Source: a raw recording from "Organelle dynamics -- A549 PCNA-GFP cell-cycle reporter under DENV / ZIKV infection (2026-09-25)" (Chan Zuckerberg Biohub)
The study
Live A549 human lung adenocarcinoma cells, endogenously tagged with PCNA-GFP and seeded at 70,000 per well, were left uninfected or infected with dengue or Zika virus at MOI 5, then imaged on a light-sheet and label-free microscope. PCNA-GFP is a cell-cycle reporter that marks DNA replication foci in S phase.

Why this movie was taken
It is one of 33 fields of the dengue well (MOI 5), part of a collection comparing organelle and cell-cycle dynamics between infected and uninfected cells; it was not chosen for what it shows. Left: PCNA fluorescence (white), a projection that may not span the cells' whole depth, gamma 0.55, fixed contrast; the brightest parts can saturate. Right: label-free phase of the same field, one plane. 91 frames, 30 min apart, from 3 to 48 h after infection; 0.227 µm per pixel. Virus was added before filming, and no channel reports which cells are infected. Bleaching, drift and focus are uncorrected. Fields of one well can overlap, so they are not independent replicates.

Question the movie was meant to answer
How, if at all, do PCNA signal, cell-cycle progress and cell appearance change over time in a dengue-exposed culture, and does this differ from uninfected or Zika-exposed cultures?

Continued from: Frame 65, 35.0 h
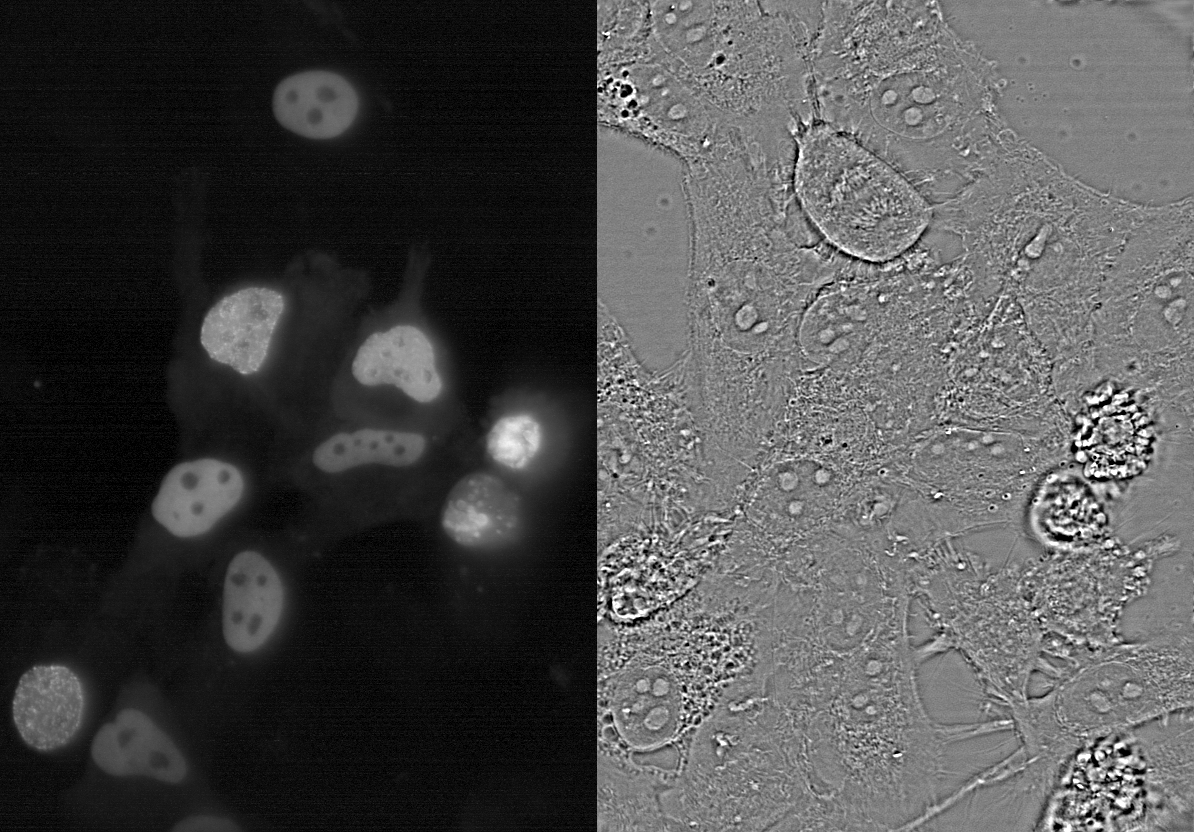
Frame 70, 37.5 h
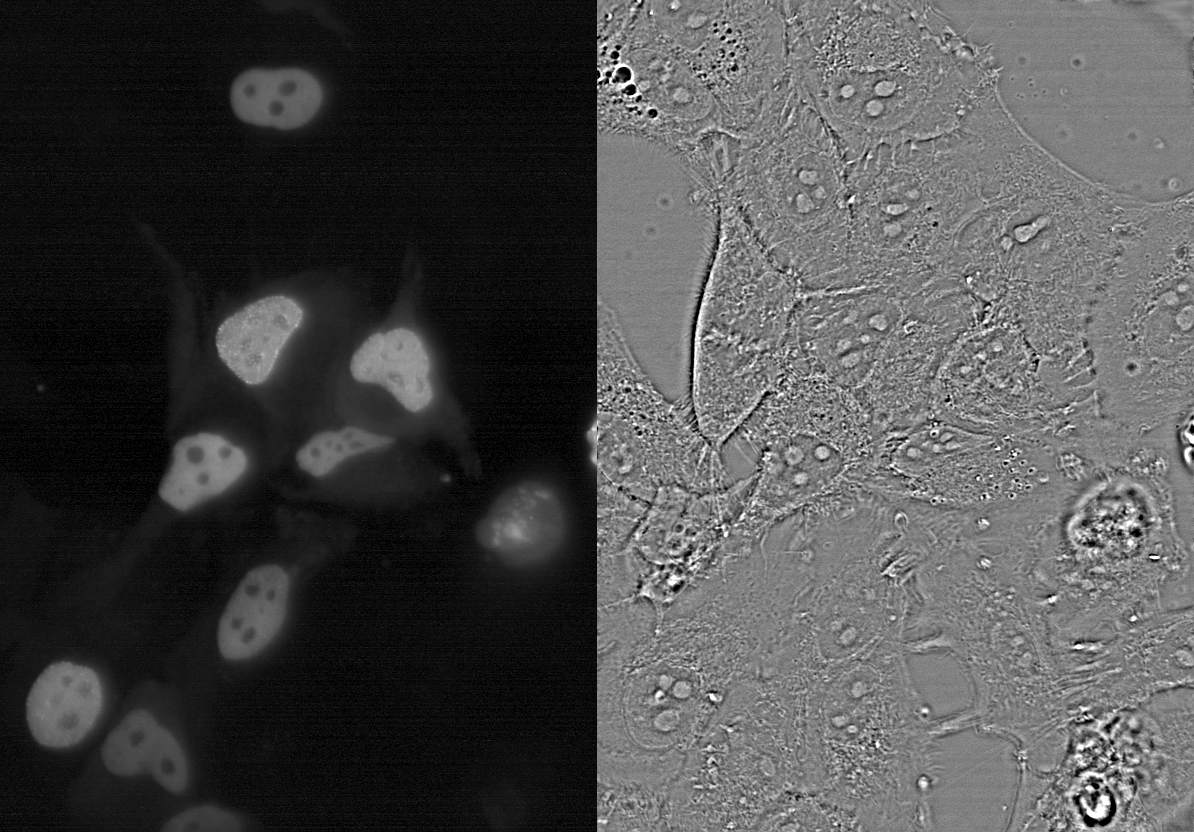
PCNA-negative cells keep dividing despite the stress around them. The upper mitotic cell is flattening by 35.5 h, and by 36.0 h two adjoining nuclei have rebuilt nucleoli, so the chromosome bands seen earlier were probably already separating in anaphase. Beside the left-hand gap, another PCNA-negative cell loses its visible nucleoli by 37.0 h, then draws in between retraction fibres by 37.5 h. This fits mitotic entry, though no plate is yet clear.

The left-edge cell clears its vacuoles by about 36.5 h. Its fine foci fade into smoother PCNA with clear nucleolar gaps and a speckled rim, suggesting that replication is advancing or ending after some 13 h. The undivided older daughter keeps a bright rim and interior specks beyond 4 h, too long for a brief repair burst, so slow re-replication or persistent damage loading is likelier.

The elongated central nucleus narrows and tapers, without condensing, as vesicles gather in its cytoplasm; tension or early retraction is possible. The rounded dead cell's PCNA dims and blurs, perhaps through degradation, leakage or focus. Infection status remains unknown.

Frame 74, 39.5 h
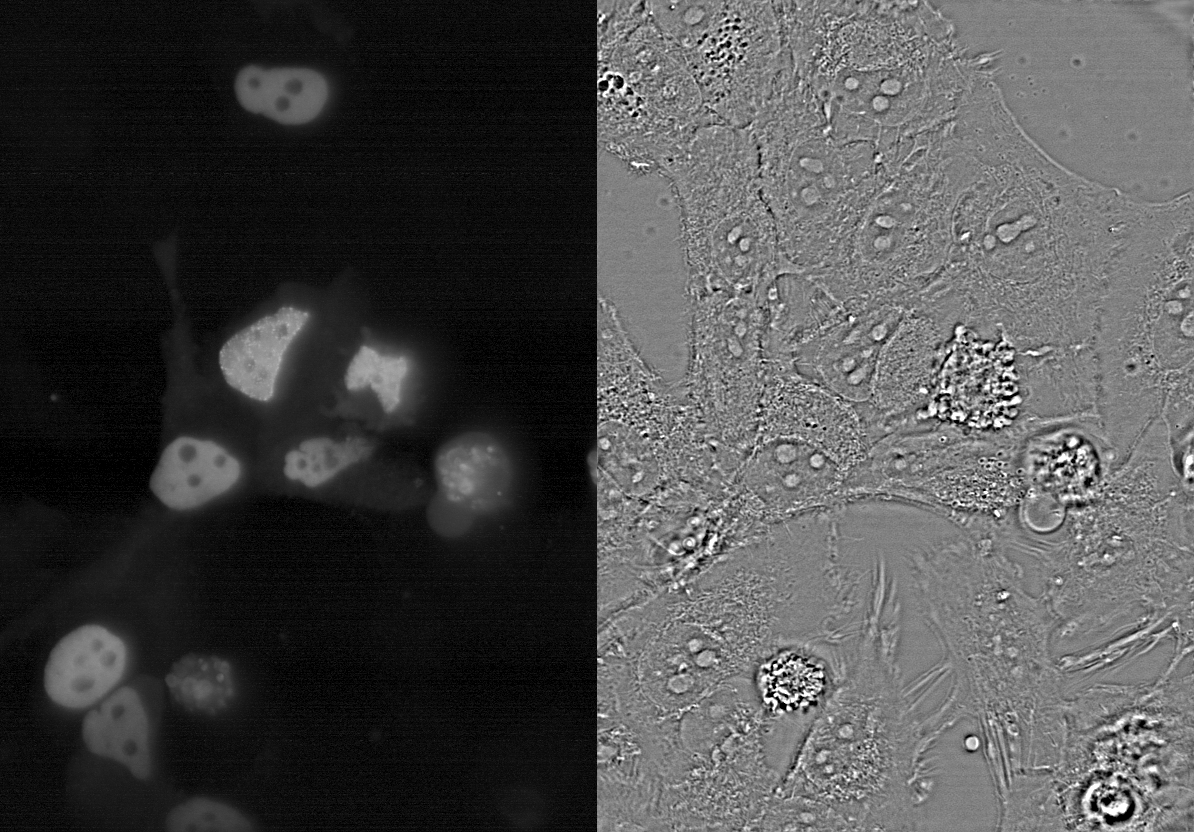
Death accelerates: two spread cells with smooth, PCNA-positive nuclei collapse within this 2 h. The lower is one of the newest daughters, which showed no foci in the 20 h since its birth, a G1 far beyond the 4–11 h of uninfected cells. It is still flat at 38.0 h. By 38.5 h it is a blebbed mass with its nucleus broken into PCNA-containing lobes, and by 39.5 h it is compact and dimmer, leaving bare substrate. The other, the right-hand of the two brightest nuclei, is an older daughter, smooth and undivided for about 17 h after S phase, so probably stalled in G2. Its cell is granular by 38.0 h, then abruptly blebs at 39.5 h as the nucleus shrinks into a bright, jagged shape. Both fit apoptosis, without visible large vacuoles first.

The older dead cell extends a clear blister filled with diffuse PCNA, so its membrane still holds protein while probably swelling toward secondary necrosis. Its clusters sharpen again, so focus better explains the earlier dimming.

Beside the left gap, the PCNA-negative cell pinches at 38.0 h and yields two respread daughters, confirming mitosis. The left-edge nucleus becomes smooth, probably G2, while the undivided older daughter keeps its specks. The elongated nucleus is now crumpled, perhaps indented by vesicles. Infection remains unproven.

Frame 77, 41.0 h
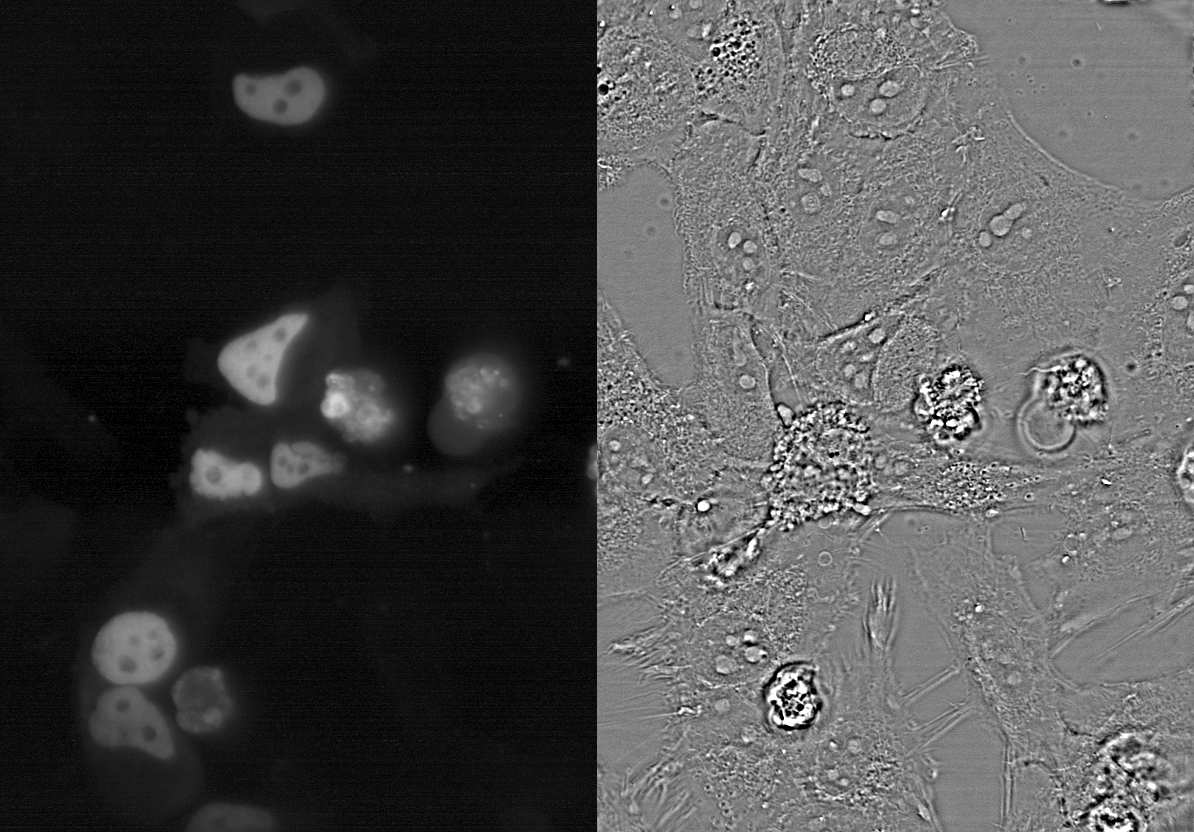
Apoptosis takes another spread cell, the third PCNA-positive cell to collapse in about 3 h. It is the cell left of the crumpled nucleus, the same one that vacuolated and cleared its vesicles at 25–28 h, so recovery bought it about 13 h. At 40.5 h it still looks flat and intact. By 41.0 h it has pulled in its long process and become a blebbed mass, while its nucleus has shrunk into a brighter, two-lobed body. The abruptness suggests all-or-none caspase activation driving contraction; no second wave of large vacuoles comes first. The cell that blebbed at 39.5 h breaks its nucleus into rounded fragments by 40.0 h, supporting apoptosis. The older dead cell's blister still holds diffuse PCNA, so it has not visibly ruptured.

The undivided older daughter keeps only a few specks at 40.0 h and is smooth by 40.5–41.0 h. After about 7 h with foci and no coarse late pattern, the clamp has unloaded again, consistent with repair or partial re-replication ending; mitosis would show that it can still leave G2. The crumpled nucleus remains uncondensed in a spread cell, favouring deformation. Neighbouring deaths could reflect infection or shared stress; neither is shown.

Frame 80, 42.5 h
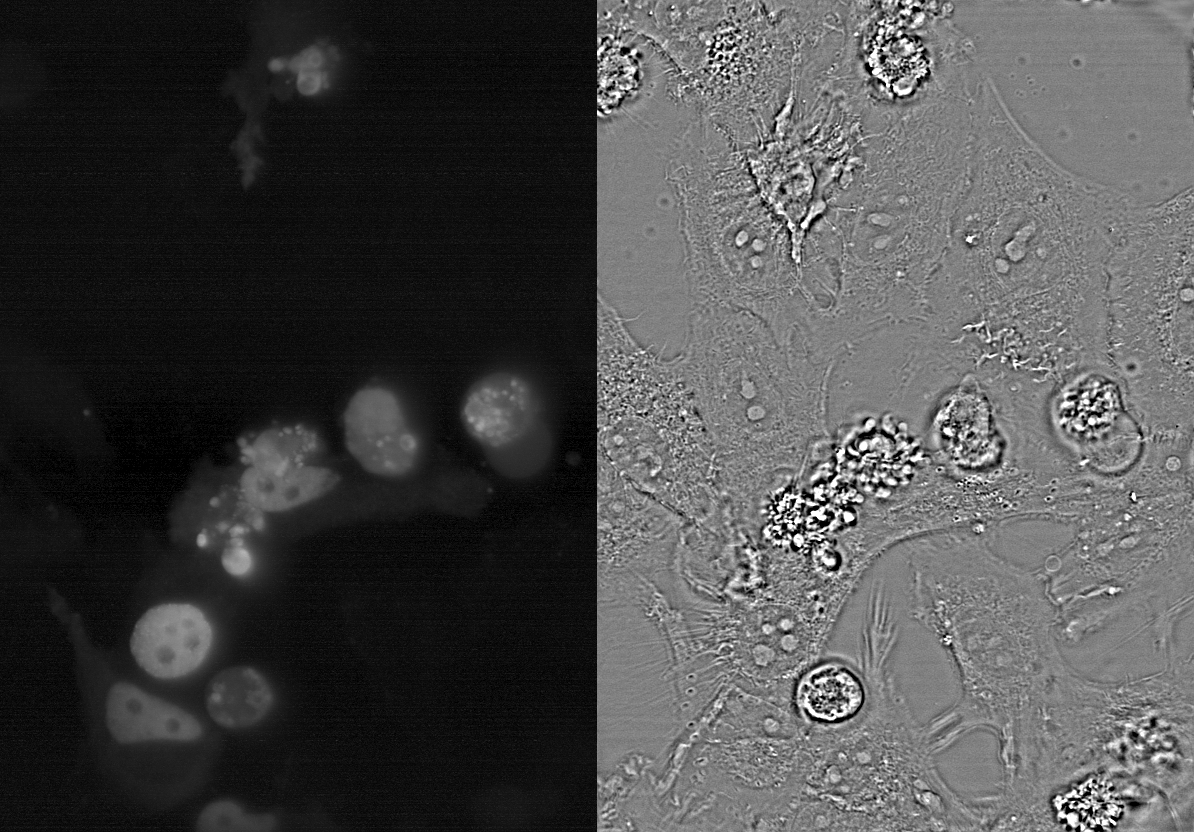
Apoptosis becomes widespread: two more PCNA-positive cells collapse within this interval. Both are still spread, with smooth nuclei, at 41.5 h. By 42.0 h the uppermost is a blebbed ball whose nucleus is already broken into lobes; it is the cell that vacuolated until 33 h, so recovery again gave no lasting protection. The undivided older daughter shrinks into a bright, jagged body at 42.0 h and disperses into granules by 42.5 h. It dies 33.5 h after birth without mitosis, although it had reached a late-S pattern at 24.5 h and carried foci again for 7 h, so neither older daughter got out of G2.

PCNA-negative neighbours also fail: one blebs at the upper left, and another retracts into a spiky body, so death is not confined to tagged cells. The cell that collapsed at 41.0 h now has PCNA-filled cytoplasm around nuclear fragments. In the 39.5 h casualty the clamp becomes largely diffuse, probably because caspases have breached the nuclear barrier while the plasma membrane still retains protein.

The crumpled nucleus and the lower-left pair remain uncondensed. Clustering fits infection or shared stress, unproven.

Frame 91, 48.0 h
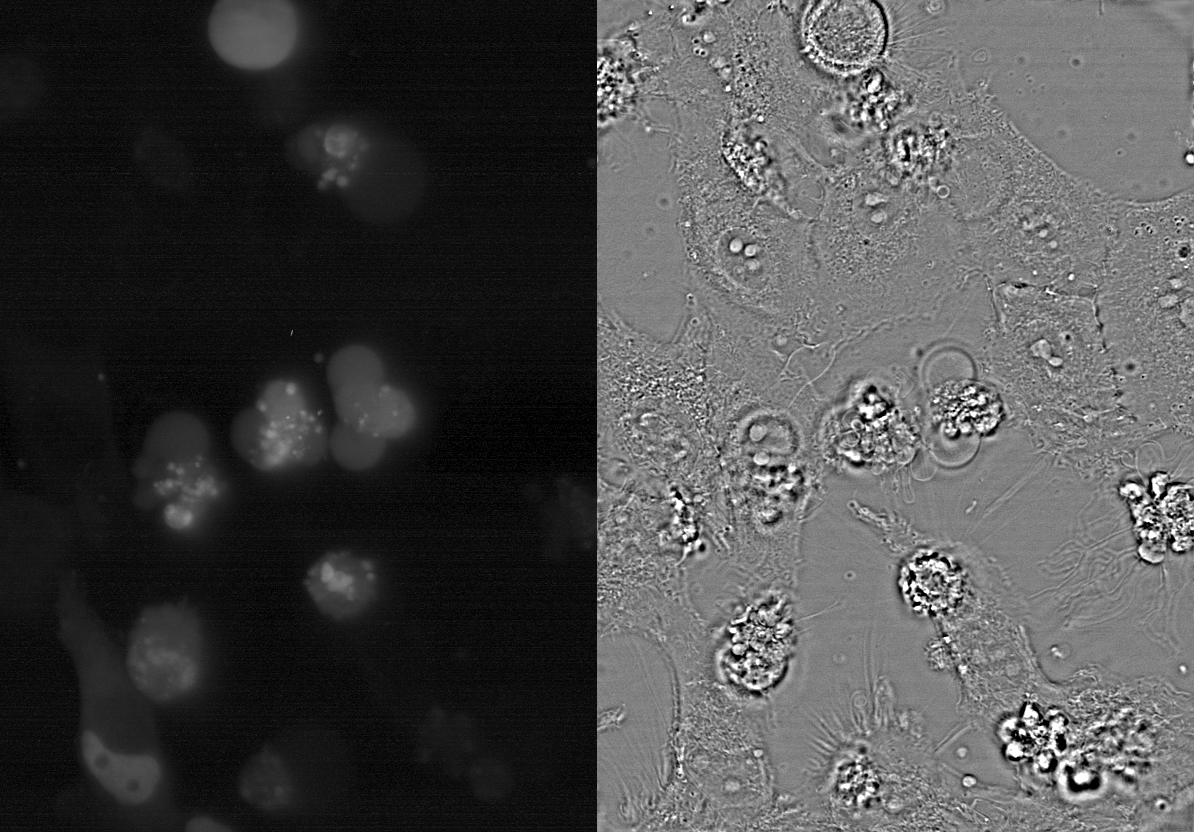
Apoptosis keeps removing PCNA-positive cells, yet survivors still attempt division. The upper round-nucleus cell of the lower-left pair, which had finished a long spell of foci at about 37 h, has condensed by 43.0 h without dividing. The crumpled nucleus, one of the newest daughters, regains a smooth oval outline and clear nucleolar gaps by 46.0–47.0 h, which confirms reversible deformation. By 48.0 h that cell too is a compact blebbed body with clumped PCNA, so relief from indentation did not save it; it showed no foci in the 29 h since birth. The pair's other cell stays spread, its nucleus now cupped but uncondensed.

Several corpses inflate clear blisters filled with diffuse PCNA, probably secondary necrotic swelling before rupture, since the membranes still hold protein.

Among PCNA-negative cells, one contracts around a central band at 46.0 h, and two nucleolated nuclei later lie there, so it probably divided; another is blebbed at the right edge from 46.5 h, beside retraction fibres. At the top, a PCNA-positive cell still spread at 47.0 h is rounded by 48.0 h with no visible nuclear boundary, probably in mitosis, although necrotic ballooning is possible. The late wave of death is absent from two uninfected fields, where I saw a single PCNA-positive collapse, so it fits dengue damage, but without an infection marker the cause in any one cell remains unproven.

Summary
PCNA-GFP reports replication in these A549 cells: the clamp loads into foci in S phase, becomes smooth outside it, and fills the cell when the nuclear envelope breaks down. Early on, the cells cycled out of step. One completed late S by 6.5 h and divided by 8.5 h. Two others divided by about 17.0 and 18.5 h after S phases of at least 11 and 12.5 h. The first cell's daughters began replicating after a G1 of only 3–4 h and kept foci for about 11 and 13 h, but neither divided. One stayed smooth for about 17 h and died at 39.5 h; the other regained foci at 33–40 h and died at 42.0 h. The daughters born at 18.5 h showed no foci before dying at 38.5 and by 48.0 h.

One cell with a large, smooth nucleus died at 19.5–20.5 h. From 25 h, several cells vacuolated: some recovered, and one collapsed at 29.0–29.5 h. From 38.5 h, PCNA-positive cells died one after another, with blebbing, nuclear shrinkage and fragmentation, probably by apoptosis. By 48 h their corpses carried clear blisters still holding PCNA, probably from secondary swelling. PCNA-negative cells, probably untagged, kept dividing at 34–38 h and probably at 24 and 46 h, though some died.

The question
Within this dengue-exposed field, PCNA-positive divisions (to 18.5 h) gave way to mostly smooth nuclei, vacuolation (25–34 h) and death (38.5–48 h). I noted no completed PCNA-positive division after 18.5 h; the rounded cell at 48.0 h is a probable mitosis. PCNA-negative cells divided, and one left-edge nucleus held foci at about 24–37 h, so there was no field-wide cycle arrest. Late loss of PCNA brightness mainly accompanies death, though bleaching could contribute.

Two uninfected fields differ. There, a few PCNA-positive cells followed in full spent about 4–11 h in G1, 14–15 h in S and 2–5 h in G2, divided as late as 44 h, and one collapsed at about 41–42 h. The early S phases here were therefore not slow; what failed later was leaving G1 or G2. A second dengue field also lost PCNA-positive divisions by about 15 h and had deaths from about 20 h. One Zika field resembled the dengue ones, with no PCNA-positive division seen after about 18 h, lobed smooth nuclei, vacuoles and many deaths, so it does not separate the two viruses. These are few fields, one well per condition, with partly related cells and no infection marker, so dengue as the cause is likely but unproven.

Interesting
The older daughters stalled after replicating, and one reloaded PCNA at 33.0 h without an intervening mitosis. This could be re-replication or damage repair in a G2-arrested cell. I am confident of the tracking and the missing mitosis, less so of the mechanism. DNA-content imaging, EdU pulses and a damage marker would separate the two.

Death fell heavily on PCNA-positive cells, whereas many PCNA-negative neighbours remained spread at 48.0 h. This could reflect shared lineage, unequal infection, or sensitivity from tagging or illumination; the rarity of death among tagged uninfected cells argues against tagging or light alone. Counting deaths by tag status across wells, with viral-antigen staining, would test it.

Vacuolation was reversible, yet two cells that recovered died about 9 and 13 h later (42.0 and 41.0 h). The vacuoles may mark transient ER or endosomal stress that leaves cells vulnerable. I am confident of the reversal but unsure of the link to death, since cells that never visibly vacuolated died too. ER and endosome markers, a viral reporter and caspase imaging would help.

The older daughters lost PCNA foci at 21.0–23.0 h, and one regained them at 22.5 h before a coarse late-S pattern at 24.0–24.5 h. Replication may have paused or proceeded in waves; similar gaps appeared in the second dengue field but not in the uninfected nuclei I tracked. Focal depth is still an alternative, so my confidence is moderate. Full-depth imaging with EdU pulses and a checkpoint (CHK1) reporter could distinguish these.

